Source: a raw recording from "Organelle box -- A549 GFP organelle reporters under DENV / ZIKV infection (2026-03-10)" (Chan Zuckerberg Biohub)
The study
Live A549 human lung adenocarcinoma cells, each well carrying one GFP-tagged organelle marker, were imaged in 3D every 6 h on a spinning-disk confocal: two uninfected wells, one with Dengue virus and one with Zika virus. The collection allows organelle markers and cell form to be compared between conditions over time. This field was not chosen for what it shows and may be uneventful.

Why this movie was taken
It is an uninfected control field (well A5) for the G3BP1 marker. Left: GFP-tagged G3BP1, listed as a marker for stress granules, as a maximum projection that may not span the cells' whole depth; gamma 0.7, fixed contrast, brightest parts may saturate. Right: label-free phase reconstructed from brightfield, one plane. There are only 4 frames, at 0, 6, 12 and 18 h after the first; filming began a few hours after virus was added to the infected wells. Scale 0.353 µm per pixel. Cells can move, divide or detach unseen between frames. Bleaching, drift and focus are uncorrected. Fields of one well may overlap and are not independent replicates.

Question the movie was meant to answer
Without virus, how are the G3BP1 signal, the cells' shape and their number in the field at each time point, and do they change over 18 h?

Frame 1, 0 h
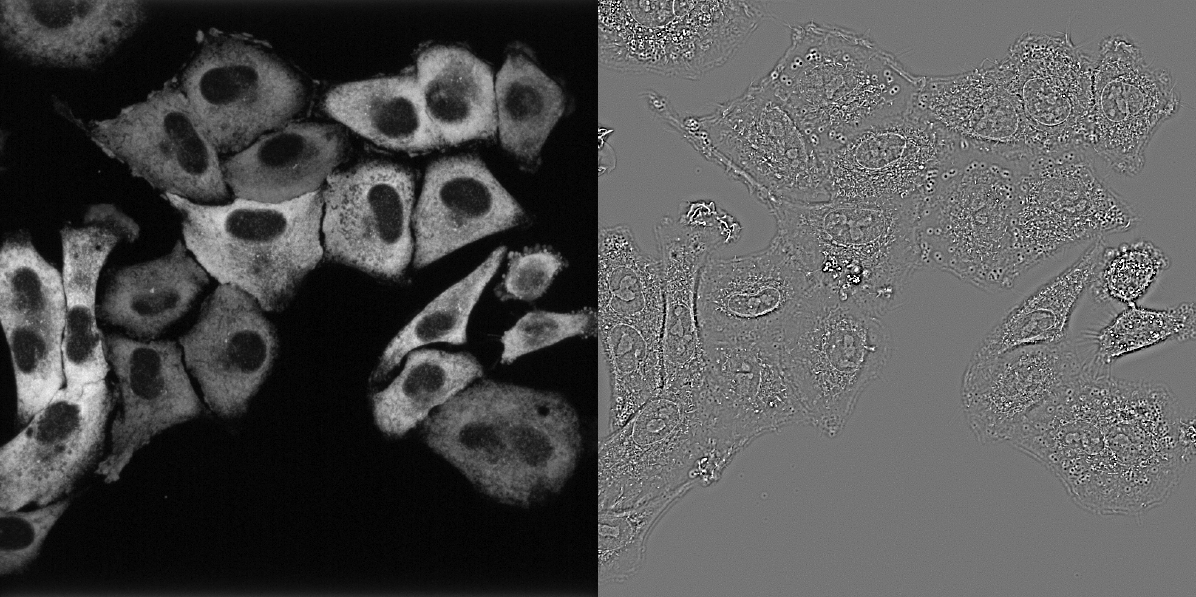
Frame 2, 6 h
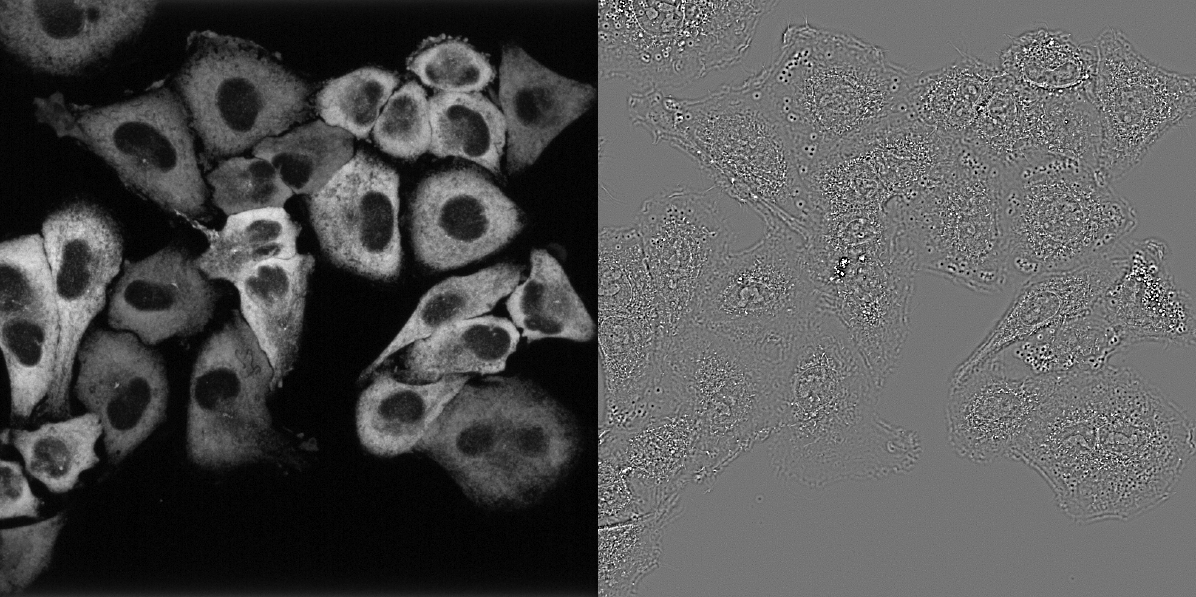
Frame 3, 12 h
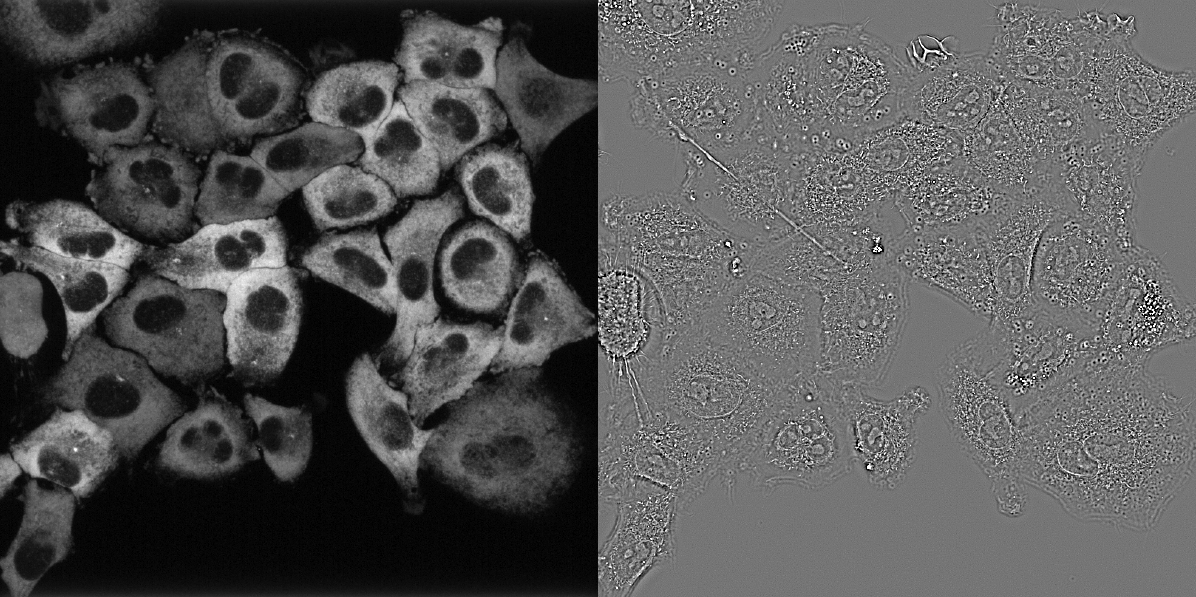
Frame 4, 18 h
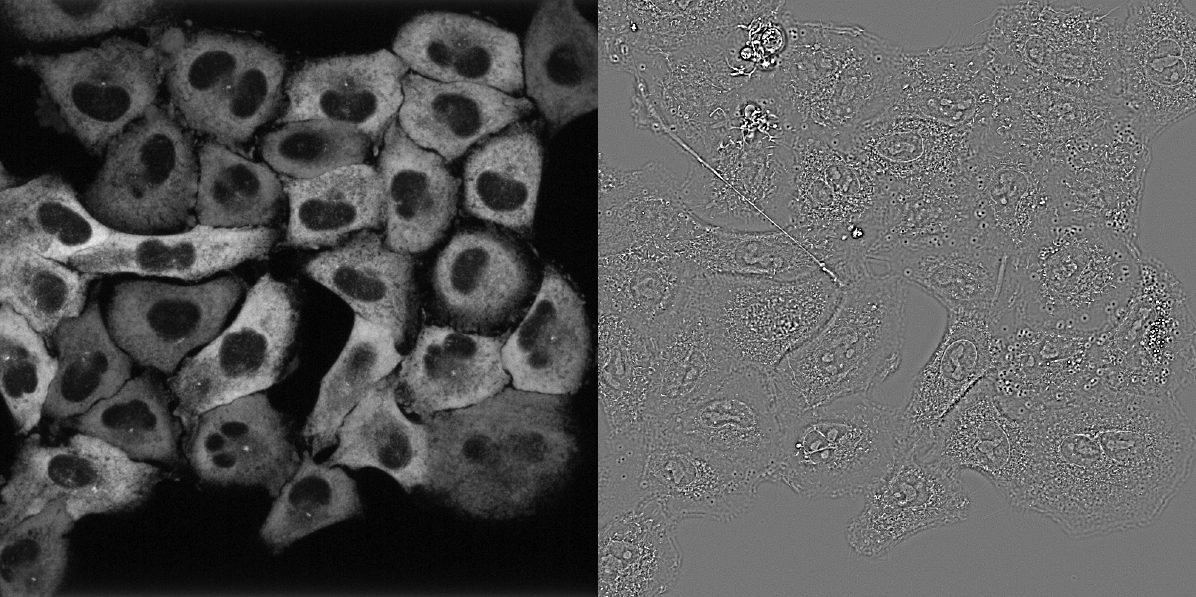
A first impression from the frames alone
Lobed, notched or paired nuclear shadows seem to become more common over 18 h without virus. Frames: at 0 h most G3BP1-excluded nuclei are smooth ovals. By 12 and 18 h many are cleft, bilobed or paired, including in cells that no longer look freshly divided. Knowledge: lobed nuclei can follow missegregation, failed cytokinesis, pressure from the centrosome or crowding. Inference: cells that divided during filming may be accumulating nuclear defects, through repeated illumination, tag overexpression or the A549 line itself. If so, it is a control drift that could be mistaken for a virus effect. The trend was judged by eye and not counted.

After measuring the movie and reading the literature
Lobed nuclei become commoner as control cells divide
In this virus-free field, none of 18 readable nuclei was deeply lobed or split at the start and about a third were by 12–18 hours, apparently after cell division; three other control fields had some lobed nuclei at the start, and the rise there was not statistically clear.

What speaks against the claim comes first. Nuclear solidity in this field is the same at 18 h as at 0 h, and automated deep concavity rises to 44% at 12 h but returns to 21%. No DNA label, mitotic frame, unlit well or parental line is available, so cause cannot be tested.

By eye, the reader's trend is present here. G3BP1-GFP leaves each nucleus as a dark shadow. With time hidden, 0/18 shadows were deeply cleft, bilobed or split at 0 h, then 4/19, 9/25 and 9/28. A second reading by the same scorer agreed (kappa 0.86; 1/18 vs 19/53, p=0.015). After striking out one pair of neighbouring cells merged by segmentation and two shallow notches, 0/18 vs 16/53 remains (p=0.007). I had seen the frames before scoring, and related cells recur, so these p values are generous. The change is a step over the first 6–12 h, not a continuing climb.

Elsewhere the result is mixed. All three other uninfected movies have deep-lobed nuclei at the first frame (1/5, 2/10, 6/9), most of them in B5_2. Two of the three rise numerically by 18 h (6/8, 6/12) and B5_2 does not (13/24). Pooled, 9/24 vs 46/88 gives p=0.25; a stratified trend is borderline at p=0.05, and vanishes when notches are counted. So some lobing precedes the later exposures, but a general drift is neither shown nor excluded.

Division is the likeliest source. Linking cells by eye from 0 to 6 h, 3/6 judged newly divided and 0/13 judged undivided had deep lobes (p=0.02). This comparison was post hoc and unblinded. The bright central cell is the clearest case: smooth at 0 h, two lobed daughters at 6 h, and a probable descendant still bilobed at 12 and 18 h. Missegregation, bending round the pole and failed cytokinesis remain inference.

Could the processing make it? A maximum projection can lay cytoplasm over a nucleus and cut a false cleft in single cells. Sharpness and contrast stay near steady, so it is unlikely to make the trend. Deep-lobed nuclei lie in brighter cells, which may be tag level, thickness or scoring bias.

Misshapen daughters after disturbed mitosis are known, nearest in PMC8035210, with inhibitor in RPE1. What is left is a baseline count in untreated tagged A549. Its use is practical: the uninfected deep-lobed fraction already spans 0/18 to 6/9 between fields at 0 h, so virus wells need matching by field, time and division before nuclear lobing is called a virus effect.

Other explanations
1. Chance of a smooth starting field, without a division effect: about 0.20. For: main vs others at 0 h, 0/18 vs 9/24, p=0.005 (39). Against: without B5_2 this is 0/18 vs 3/15, p=0.08 (40), and 3 of 4 fields rise numerically.
2. Damage from light, handling or time in culture accumulating over 18 h: about 0.12. For: 2 of 3 other fields also rise, and stratified p=0.05 (27, 39). Against: lobes exist at first frame in all three; one of three does not rise. No unlit control, so not excluded.
3. Crowding: about 0.05. Covered area in the main field rose from 40 to 59% (13), so it is confounded. Against: B5_2 was more lobed (6/9) at 24% cover; but A5_7 and B5_11, also sparse (28, 26%), were not (13, 39).
4. Projection, overlying cytoplasm or segmentation producing the trend: about 0.08. The maximum projection can let bright cytoplasm above or below a nucleus cut a false cleft, and one merged pair and two generous calls were found (39). Against: steady sharpness and contrast (21), and a three-part nucleus seen at both 12 and 18 h in what looks like the same cell (39).
5. Tag level: deep-lobed nuclei lie in brighter cells within a frame (rank difference 0.14, p<0.001) (27). Cell thickness or hole contrast could give the same, and a scoring bias towards bright cells is possible.

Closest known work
Nearest: PMC8035210 (opened, passages, 23, 36), Hart et al.: mitotic errors give misshapen, micronucleated or multinucleated nuclei, tracked live. Same: odd nuclei follow mitosis. Differs: RPE1, CENP-E inhibitor, mostly absent in DMSO.
PMC7072206 (opened, passages, 37): excess TPX2 in RPE-1 gives doughnut nuclei from telophase into interphase. Differs: overexpression, rings.
PMC12669695 (opened, passages, 28): Aurora A inhibition in HeLa bends chromosomes round the poles and changes nuclear solidity. Differs: drug or siRNA.
PMC10620154 (abstract 25; word search 33 found no micronucleus, nuclear-shape or A549 passage): light prolongs mitosis.
Others in 18–20, 24–26, 29, 32, 35: titles and abstracts only.
Left as new: only counts for untreated A549 G3BP1-GFP fields; ten searches found no such rate, which does not show that none exists.

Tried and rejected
Solidity and concavity as stand-alone tests: moderate validity, no steady trend (27, 31).
Whether the G3BP1 bright spot sits in the notch (centrosome model): 30% within 45 degrees against 25% by chance, p=0.23, n=113, median angle 96 (21). The detector reported a spot for every nucleus, so this neither supports nor excludes the model.
Phase panel as independent nuclear outline: too granular (22).
Infected movies not scored: aggregates and vacuoles disturb the shadows (16, 17).

